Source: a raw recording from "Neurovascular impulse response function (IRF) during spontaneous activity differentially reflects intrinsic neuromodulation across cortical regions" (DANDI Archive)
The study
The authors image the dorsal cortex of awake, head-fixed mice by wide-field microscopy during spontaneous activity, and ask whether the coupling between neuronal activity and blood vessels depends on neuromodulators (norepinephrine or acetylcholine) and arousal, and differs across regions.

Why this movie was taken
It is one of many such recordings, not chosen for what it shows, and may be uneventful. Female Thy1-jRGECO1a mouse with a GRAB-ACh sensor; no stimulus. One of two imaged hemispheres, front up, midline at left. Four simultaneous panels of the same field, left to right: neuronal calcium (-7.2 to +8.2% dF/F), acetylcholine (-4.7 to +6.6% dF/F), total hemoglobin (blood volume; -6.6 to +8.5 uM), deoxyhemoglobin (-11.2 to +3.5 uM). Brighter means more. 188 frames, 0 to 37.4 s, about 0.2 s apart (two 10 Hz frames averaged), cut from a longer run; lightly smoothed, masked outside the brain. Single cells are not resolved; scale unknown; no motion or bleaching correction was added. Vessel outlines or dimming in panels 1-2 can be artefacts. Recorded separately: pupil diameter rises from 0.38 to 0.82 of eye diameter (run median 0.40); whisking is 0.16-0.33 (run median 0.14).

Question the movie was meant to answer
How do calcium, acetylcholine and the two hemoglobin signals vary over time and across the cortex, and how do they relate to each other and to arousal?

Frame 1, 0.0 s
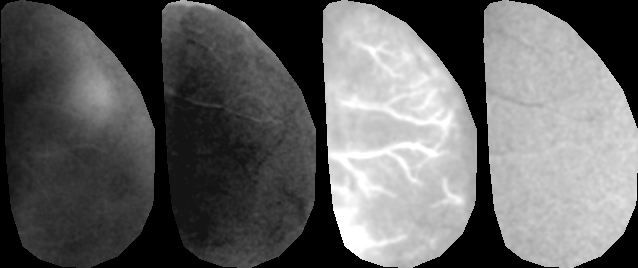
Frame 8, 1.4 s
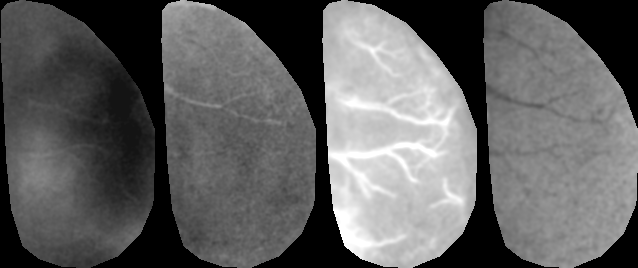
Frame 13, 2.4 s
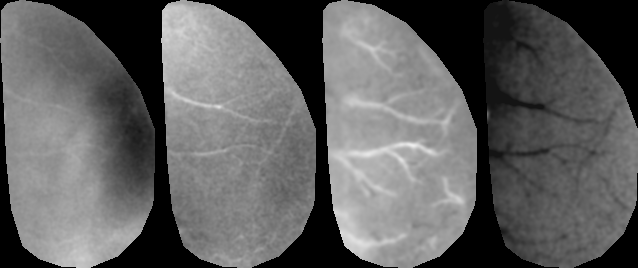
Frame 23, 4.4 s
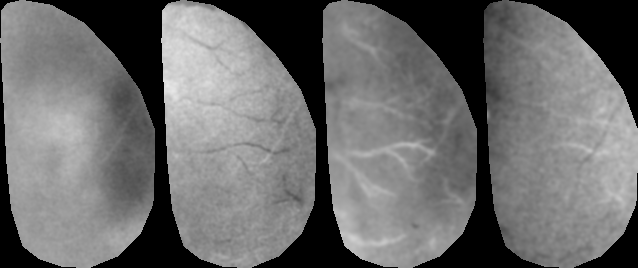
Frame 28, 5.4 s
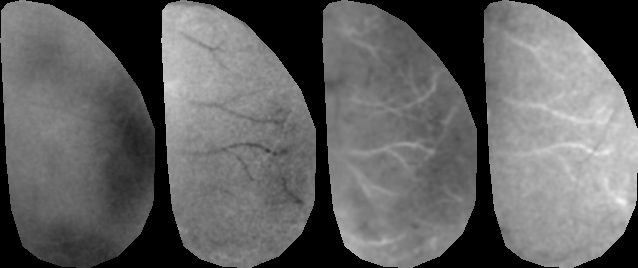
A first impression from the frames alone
Opposite signs of coupling at the same time: slow global blood loss with rising activity, and fast local gain behind local activity. Seen: blood volume falls from strongly positive at 0.0 s to its lowest at 32.0 s while mean calcium rises and the cortex passes from patchy activity to its strongest bursts; the pupil trace rises too. From the notes' measurements, once the hemisphere mean is removed, volume follows local calcium by about 1 s, and burst territories gain only about half a micromolar against a global loss of about 10 uM. Established: neurovascular coupling normally gives local dilation, and arousal can add a global, partly noradrenergic, vascular component. Inference: the two components add, so conventional coupling would look inverted here if the global term were left in. Three other recordings in the set do not show this tight inverse link, so a drowsy-to-alert transition may be needed. It is a single drift in one direction, so cause is open.

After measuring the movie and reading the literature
Brain-wide blood loss while active spots gain blood
In one of six recordings, blood volume fell across the whole imaged hemisphere as the pupil widened and the cortex became more active, while in all six recordings small patches that became more active than the rest usually gained a little blood about one second later.

What cannot be tested comes first: there is no EEG, EMG, norepinephrine signal, vessel diameter or remainder of the run. The cause of the blood loss is therefore inferred, and it rests on one event.

Active cortex normally gains blood about a second after neurons fire. In this recording the imaged hemisphere as a whole does the opposite. As the pupil opens from 0.38 to 0.82 and mean calcium climbs, blood volume falls about 10 uM. All 287 tiles lose blood, vessels more than other pixels; a uniform lamp drift would not draw vessels.

The fall is not one smooth ramp. More than half occurs in the first 5-7 s, including a 2.2 uM step in 0.4 s with a calcium jump and a mostly medial deoxyhemoglobin trough, where movement may contribute. A slower fall follows from about 13 to 32 s. After 20 s the link has largely ended.

Beneath it, ordinary coupling persists. Patches more active than their surroundings gain blood 1.0 s later (r 0.48; +0.45 uM per event against +0.02 at random times; 80% of 930 events). This survives removing the first 5 s, excluding clipped tiles, and leaving the hemisphere mean in the blood signal. A fit with calcium alone gives a negative weight; adding pupil separates -1.62 uM per 0.1 pupil from +0.245 uM per % local calcium. So the first reader's point about an apparent inversion holds here, but local activity explains little of the variance (R2 +0.013).

The local gain repeats in 5 of 5 other movies, the global inversion in 0 of 5. Pupil weights in the other four with pupil are near zero or positive. In the same mouse another calcium and pupil rise came with a small blood gain. A widening pupil alone therefore does not predict the loss.

Leakage of calcium light into the blood channels should act locally and instantly; the local slope is 0.002 uM per % against -0.19 globally.

The likeliest reading, about 60%, is exit from a drowsy or sleep-like, vasodilated state; arousal within wakefulness is about 25%. Against the first, the starting pupil equals the run median, and strong fast calcium fluctuation also occurs in a movie without the loss.

Waking is known to lower cortical blood volume, and the nearest paper opened, PMC10352318, says this can overwhelm evoked increases. A local-plus-global split tied to pupil is also published, with opposite pupil sign. The dataset's abstract already pairs calcium with norepinephrine and names vasoconstriction. This is a clear single example of established physiology, not a new phenomenon.

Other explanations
1) Arousal-linked, possibly noradrenergic, constriction within wakefulness (about 25%). For: pupil-HbT r -0.95, the dataset's abstract, starting pupil at run median. Against: pupil coefficients near zero or positive in the other 4 movies with pupil and no drop in the same mouse. 2) Startle or movement, including a change in brain position or venous volume (about 7% as main cause). For: -2.2 uM within 0.4 s, medial HbR trough, largest between-frame shift 0.55 px. Against: the separate 13-32 s fall. 3) Illumination drift, bleaching or residual optics (about 5%). Against: vessel-patterned loss, HbR and HbO moving separately. A uniform offset could add, and raw light levels are not available. 4) Calcium light leaking into the hemoglobin channels, or uncorrected absorption in Ca (below 5%). Against: local zero-lag frame-difference slope 0.002 uM per % against -0.19 globally; fine-scale Ca-on-HbT slope is +0.15% per uM, the wrong sign. Not excluded: vessels may misrepresent tissue, and global frame differences are negatively correlated in 6 of 6 movies (r -0.02 to -0.36), cause unknown. 5) Local activity itself constricting vessels (below 5%): local sign is positive in 6 of 6.

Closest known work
Nearest: PMC10352318 (opened by passages): awakening lowers blood volume within seconds, attributed to noradrenergic tone, and can 'overwhelm' sensory-evoked increases. Same logic; differs in neonatal focus, stimuli and, in the passages read, no calcium imaging. PMC7758068 (opened by passages): adult head-fixed mice; HbT up to 30 uM higher on entering NREM and reversed on waking, larger again for REM to awake; has EMG and LFP; no calcium maps in the passages read. PMC9941497 (opened by passages): arterioles constrict on awakening and microarousal. PMC4922613 (opened by passages): local plus global pupil-linked split of mouse hemodynamics, but its dilations go with MORE blood. PMC11177117 (opened by passages): a matching four-colour method with crosstalk estimates. PMC8802326 (abstract only): arousal-state hemodynamic changes can be several times sensory-evoked ones. Left as new: only showing both signs in calcium and blood maps of one spontaneous event.

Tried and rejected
A hemisphere-wide dilation after global Ca: correlograms oscillate with inconsistent peak lags, so none is claimed. A general negative pupil weight: rejected, near zero or positive in the other 4 movies with pupil. Two-term model as a strong predictor of blood volume: rejected; local Ca adds R2 0.013 here, and the pupil+local fit reaches only 0.026-0.099 in the other four. Ca rise and HbT loss match weakly in space (r +0.26, that is slightly less loss where Ca rose more), and early and late loss maps only partly agree (r 0.39). Without mean removal the high-passed local correlogram is not positive near +1 s here (peak 0.29 at -2.6 s, -0.21 at 0). ACh was not separated from Ca or pupil. PROCESSING: display clipping does not create the result: tiles with under 0.5% clipped samples give local r 0.52 (169 tiles) and global r -0.89. Averaging two 10 Hz frames and 1-1.5 px smoothing are too short and fine to create a 1 s lag or a 30 s drift. Widefield depth mixing could weight vessels. The excerpt was drawn from the half of the run where pupil varies most, which favours finding a large pupil-linked drift, and 37 s cannot show whether it recurs. Mean subtraction could force opposite local signs, but shift nulls and the fit without HbT mean subtraction keep the local sign.

